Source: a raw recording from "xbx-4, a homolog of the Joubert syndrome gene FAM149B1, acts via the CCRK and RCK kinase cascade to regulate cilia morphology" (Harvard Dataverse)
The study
The authors study XBX-4, the worm homolog of the Joubert syndrome protein FAM149B1, in sensory cilia of live C. elegans, comparing wild type with dyf-18 mutants (DYF-18 is the worm's CCRK kinase). The deposit holds time-lapses of amphid, phasmid and AWA cilia, with kymographs and particle velocities.

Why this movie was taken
It is one of several wild-type amphid recordings made for possible kymograph analysis. All recordings were deposited, including ones filed as not moving or discarded, so movement should not be assumed. It shows a live head, with amphid cilia. Grey is GFP::XBX-4, expressed from the xbx-4 promoter (promoter and tag order inferred from the file name); dendrites and autofluorescence may also appear. Single plane, one channel (488 nm), 201 frames 0.301 s apart (0 to 60.2 s), 0.133 µm per pixel, 512 x 512 px. No stimulus is recorded; age, immobilisation and orientation are unknown. Frames are lightly smoothed, with fixed contrast (gamma 0.5; brightest spots may clip) and no bleach correction. The stack was probably motion-aligned, so shifting black edges and whole-image jumps or rotations may be artefacts.

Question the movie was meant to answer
Where is GFP::XBX-4 in wild-type amphid cilia, and do any particles of it move along them, and if so how fast?

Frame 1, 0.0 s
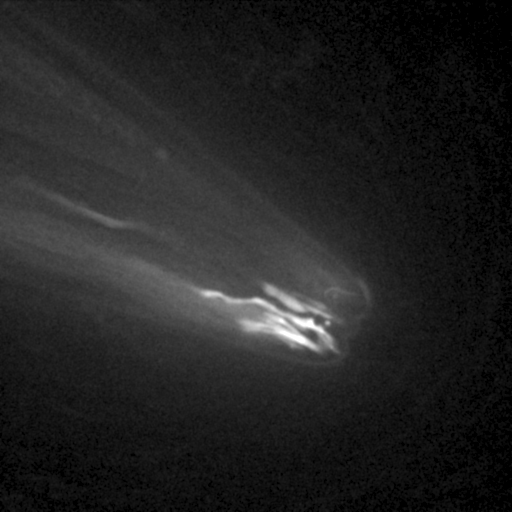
The amphid is the worm's main chemosensory organ. On each side of the head, neurons send dendrites forward to the nose, where they end in cilia, many of which run together through a glial channel that opens to the outside. Cilia make no protein, so intraflagellar transport (IFT) must supply them. In other work, kinesin-II and OSM-3 carry trains outward at about 0.7 µm/s along the middle segments, OSM-3 alone reaches about 1.3 µm/s in the distal segments, and dynein-2 brings trains back. The CCRK kinase DYF-18 helps regulate this traffic and cilium length. The recording tests whether XBX-4 rides along or simply resides in the cilium.

In this wild-type head, GFP::XBX-4 is concentrated in elongated, overlapping processes converging on the nose tip, so the protein is strongly enriched in or near the cilia. It fills much of their length rather than sitting only at their bases. A wavy process trailing backward and a fainter one farther back are probably dendrites, suggesting some XBX-4 lies outside the cilia. The separate group nearer the midline may be the other amphid or other ciliated endings. Without a base marker, segment boundaries are uncertain, and one frame cannot distinguish moving trains from a static or diffusing pool.

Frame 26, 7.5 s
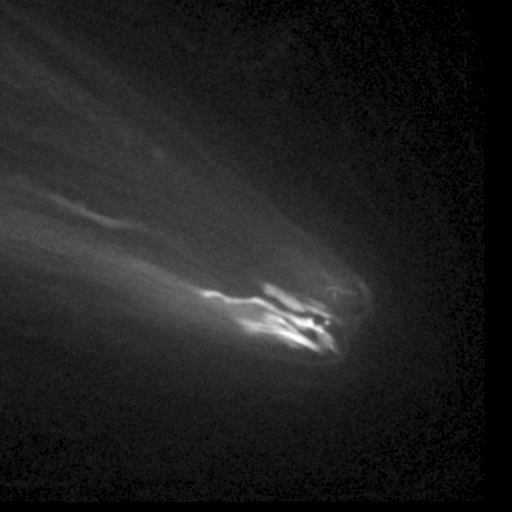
The GFP::XBX-4 pool holds its place over these 7.5 s while losing roughly a tenth of its brightness: the same processes are lit along the same lengths, and the small spot among the tips neither advances nor retreats. The body background dims by about the same fraction, so bleaching explains the loss better than export. At the speeds known for outward IFT, a train would cover about 5 to 10 µm in this time, so the fixed pattern suggests that much of the XBX-4 is resident, or is exchanged evenly enough to look steady. This does not exclude transport, since faint trains could be hidden in the overlapping bright cilia.

The wavy process and the fainter one farther back also keep their shapes, with no particle visibly travelling along them. The head itself probably drifted nearly 4 µm forward, since alignment has shifted the image border, and the tissue well behind the nose lags the cilia by about 0.3 µm.

One refinement: the bright bundle spans roughly 14 µm, longer than the usual 7 to 8 µm channel cilium, so it probably includes dendrite ends or staggered cilia; in other work the bases of ADF and ADL cilia lie about 4 µm apart in the channel [PMC13732483].

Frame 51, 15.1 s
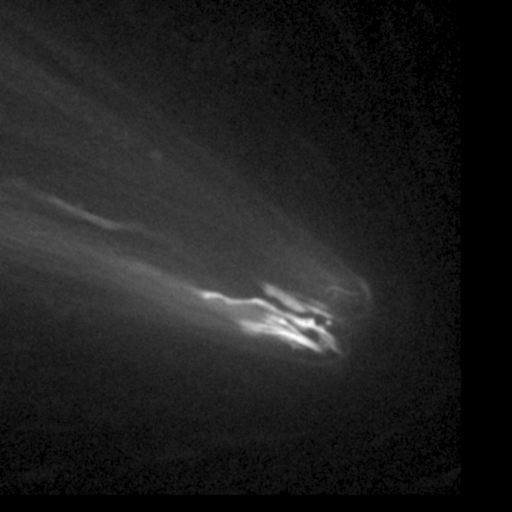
The amphid's GFP::XBX-4 pool is still in place after 15 s, but the tissue behind it has moved. At about 11.4 to 12.0 s the bright stretch of the far dendrite-like process lurches toward the nose by up to about 2 µm and is back near its old place within a second, while the cilia, the wavy process and a dim spot deeper in the head hardly move. Something that fast and reversible is not IFT cargo; a brief flexing or refocusing of the process is likelier, perhaps from a twitch of head or pharyngeal muscle, though nothing here reports muscle activity.

The cilia stay lit along the same lengths, and the spot near their tips neither enters nor leaves a process. A small bead within the outer bundle looks slightly clearer but has not advanced, so it is more likely a fixed concentration, or a crossing of two processes coming into focus, than an IFT train. This strengthens the case for a largely resident or evenly exchanging pool, though faint cargo could still escape notice.

The head has probably slid about 3 µm further forward, judging by the alignment border, and the deep tissue again lags slightly, by about 0.3 µm tailward and as much sideways.

The faint hook and curved rim at the nose are probably mouth and body cuticle autofluorescence rather than XBX-4.

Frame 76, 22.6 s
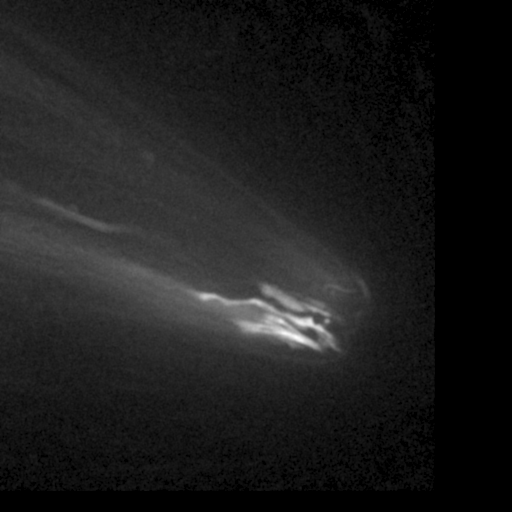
The head is probably bending or turning slightly as well as lengthening, while the GFP::XBX-4 pool in its cilia stays in place. Relative to the ciliary tips, the far process and the dim spot deeper in the head have each shifted about 1 µm, roughly 0.6 µm tailward and 0.8 µm sideways toward the outer bundle; the back end of the wavy process has moved about 0.4 µm, almost all sideways. This is the largest such shift so far. The alignment border implies the nose itself advanced about 3.5 µm, so the tissue behind it is following more slowly and at a slight angle, perhaps as head muscle relaxes; tilt could contribute. It matters for speeds, because such stretch could make a fixed dendritic structure appear to creep backward at about 0.1 µm/s. The camera's own fixed texture, over which the advancing head slides at about 0.5 µm/s, also appears to run backward along the aligned processes and could pass for slow inward transport.

A small bump is now distinct on the far process. The cilia keep their lengths, and the spot among the tips remains beside the same processes. The bead in the outer bundle has blurred without advancing, favouring focus or overlap over an IFT train. No travelling XBX-4 particle is discernible, though faint ones remain possible.

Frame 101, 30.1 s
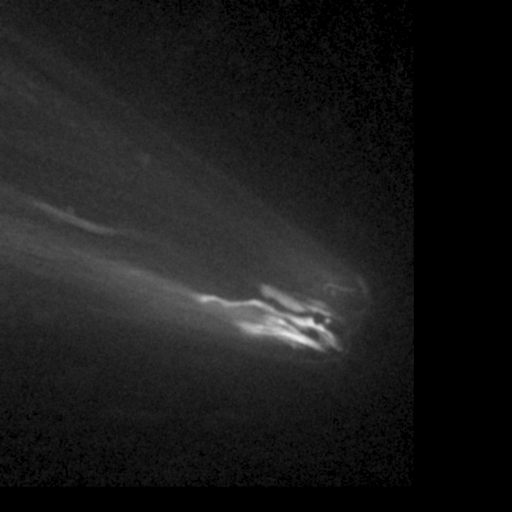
The head is still creeping forward, but the tissue behind the nose now lags less. The alignment border implies about 3 µm of further advance, while the far dendrite-like process and the dim deep spot fall back only about 0.4 µm relative to the cilia, compared with roughly 0.6 µm before. They also shift about 0.5 µm sideways, so the head is still turning or tilting a little, but most of the motion is the head moving as a unit.

The far process still carries its small bump. The bump keeps its place along the process and shifts with the tissue, so it is probably a fixed swelling or a neighbouring structure rather than moving cargo.

In the cilia, GFP::XBX-4 keeps the same distribution, though most processes have lost about a third of their starting brightness, as has the body background, which points to bleaching. The spot among the tips stays put. A train at known IFT speeds could cross a typical channel cilium in about 10 s, so a pattern held for 30 s argues for a resident or steadily replenished pool. It cannot rule out a faint moving fraction.

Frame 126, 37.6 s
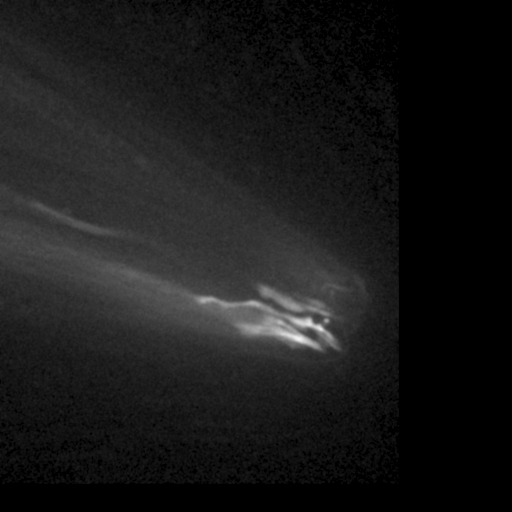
The head keeps easing forward, but more slowly: the alignment border implies about 2 µm of advance, compared with about 3 µm in earlier intervals. The far dendrite-like process and the dim deep spot each fall back about 0.3 µm relative to the ciliary tips and shift a similar distance sideways. The lengthening and turning therefore continue, only a little more slowly than before.

The small bump on the far process is fainter but still stands where it did, without travelling along the process. Nose cuticle and fine detail in the ciliary bundle soften too, so a focus change probably explains the fading better than cargo leaving.

GFP::XBX-4 still occupies the same lengths of the cilia, and the spot among the tips stays beside the same processes. The dimming is now uneven: the backs of the processes fade more than the arm reaching the outer tip, which hardly fades, as a slight tilt bringing the tips into focus would produce. No train is discernible, which again fits a resident or evenly exchanged pool. Softer focus, however, makes faint moving particles harder to exclude here.

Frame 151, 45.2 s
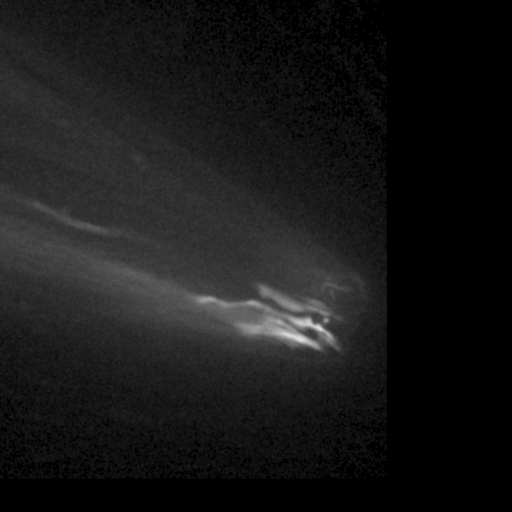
The head is still easing forward, while the GFP::XBX-4 pool in its cilia stays where it was. The alignment border implies about 1.7 µm of advance, a little less than before. The far dendrite-like process and the dim deep spot still fall back about 0.3 µm relative to the cilia, but no longer shift measurably sideways, so the turning has paused while a slight lengthening goes on.

The small bump on the far process has faded further, to little more than a smear at its old place, with no particle seen leaving along the process, so a focus change remains the likelier reason. The mouth cuticle is a little crisper while the spot among the tips softens without moving. A faint thin extension beyond the inner group's tips stands out better now, but it was dimly present from the start and has not lengthened. It holds its brightness while its surroundings fade, so it is probably a ciliary end or cuticle coming into focus rather than cargo travelling outward.

The ciliary lengths are unchanged after 45 s, still fitting a resident or evenly replenished pool; faint trains remain possible.

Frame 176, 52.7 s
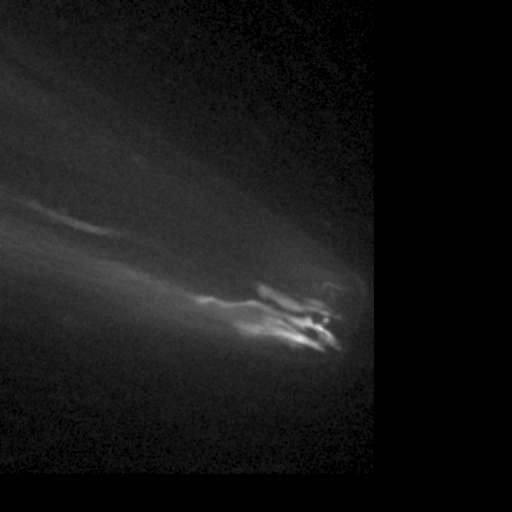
The amphid's GFP::XBX-4 keeps its distribution while its signal goes on fading. The same ciliary lengths stay lit, and the spot among the tips keeps its place without entering a process. The wavy process, the bead and the inner group lose brightness faster than the arm reaching the outer tip, which barely changes, so focus or tilt probably adds to bleaching. The faint extension beyond the inner group's tips also stays put, so it is more likely a fixed ciliary end or cuticle than cargo arriving. Over these 7.5 s a train at known outward IFT speeds would cover about 5 to 10 µm, but no particle can be followed. That fits a mostly resident or evenly exchanged pool, with faint trains still not excluded.

The head advances about 1.9 µm by the alignment border, close to the last interval, so its creep has levelled off rather than continued to slow. The far dendrite-like process and the deep spot each fall back by only about 0.2 µm relative to the cilia, with little sideways shift. The head is therefore moving nearly as a unit. The mouth cuticle fades slightly, probably through bleaching and focus.

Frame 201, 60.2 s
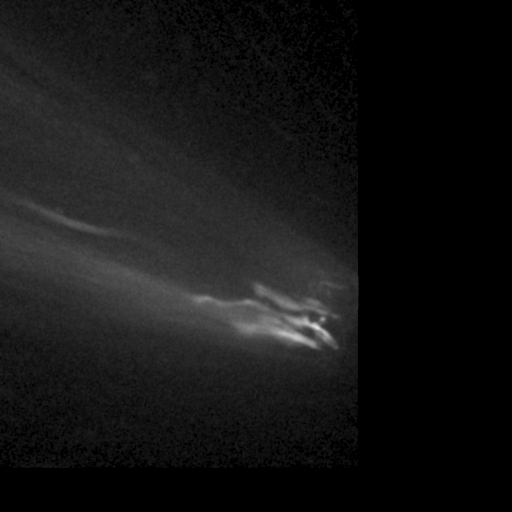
The amphid cilia end the minute with the same GFP::XBX-4 distribution but much less signal. The spot among the tips keeps its place beside the same processes, and no particle can be followed along a cilium or dendrite. The wavy process, the bead and the inner group are down to about a third or two fifths of their starting brightness, while the spot and the arm reaching the outer tip keep about two thirds. The body background has halved, so bleaching accounts for much of the loss, and tilt or focus probably for the difference. Whole-minute persistence of the pattern favours a largely resident pool or one replenished as fast as it leaves. Telling these apart would need photobleaching recovery.

The ciliary tips keep their positions relative to one another to within about 0.05 µm in this interval, so no cilium visibly shortens or grows.

The head advances another 2.2 µm by the alignment border, so its creep continues without slowing, and the curved rim of the nose slides out of the recorded area. The far process and the deep spot both lag the cilia by only about 0.1 µm. At roughly 0.3 µm/s, this body motion could mimic slow transport if left uncorrected.

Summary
Amphid neurons extend dendrites to the nose, where their cilia sense chemicals. Cilia make no protein, so transport from the cell or diffusion must supply them; in other work, IFT motors carry many cargoes. In this head, GFP::XBX-4 fills elongated, overlapping processes at the nose from 0 s, with weaker signal in probable dendrites behind.

Over 60.2 s the same lengths stayed enriched, the spot among the tips kept its place, and no particle could be followed. Brightness fell throughout: the body background halved, the wavy process, bead and inner group dropped to a third or two fifths, and the outer tip arm and the spot kept about two thirds. Bleaching, with tilt or focus shifting toward the tips, probably explains this.

The head advanced roughly 20 µm by the alignment border, faster until about 30 s than afterwards. Deep tissue lagged the cilia in every interval, most between 15 and 23 s, by about 2.5 µm tailward and 2 µm sideways in all, suggesting slight bending or turning as well as stretch. At about 11.7 s the far dendrite-like process lurched up to 2 µm noseward and recovered within a second. The faint extension beyond the inner tips was dimly present from the start and stood out better by 45.2 s.

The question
The movie answers this partly. Location is fairly clear: GFP::XBX-4 is enriched along much of the amphid ciliary region, not confined to one end, with some signal in probable dendrites. The 0.0 and 15.1 s frames show this best. Without a base or axoneme marker, transition zones and segments cannot be assigned.

No directed movement was found, so I can give no speed. With every frame used, position-time plots along the lower bundle, the wavy process, the outer tip arm and the inner group show no tracks at 0.7 to 1.3 µm/s in either direction. Artificial trains added at 10% of local brightness, even four in the minute, stood out clearly, and at 5% modestly. Brighter trains moving steadily for several seconds are therefore unlikely there; fainter, shorter or heavily overlapping ones could be missed. Faint backward streaks at about 0.2 to 0.5 µm/s follow the head's drift over the fixed camera texture and are not transport. The persistent pattern fits a resident or evenly replenished pool, but does not show that XBX-4 is immobile.

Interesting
1. The wavy process ends in a bright, slightly swollen back end that persists throughout, about 20 µm behind the farthest tip. That is too long for one channel cilium, so XBX-4 may collect in a distal dendrite, or the process may simply leave focus there. Confidence is low to moderate. A transition-zone marker and z-stacks would tell.

2. The spot among the tips stays separate from the processes for 60 s while dimming less than most of them. It could be a cilium seen end-on, a fixed tip concentration or, more speculatively, material shed from a cilium. Confidence in its persistence is high, in its identity low. A membrane or axoneme marker with z-stacks would help.

3. Dimming is graded: the wavy process, bead and inner group lose most, the lower bundle about half, the outer tip arm and spot least. This could reflect different exchange of XBX-4, but tilt bringing the tips into focus is at least as likely. Confidence in the gradient is moderate, in its cause low. Photobleaching recovery in each compartment, with a co-expressed reference fluorophore, would test it.

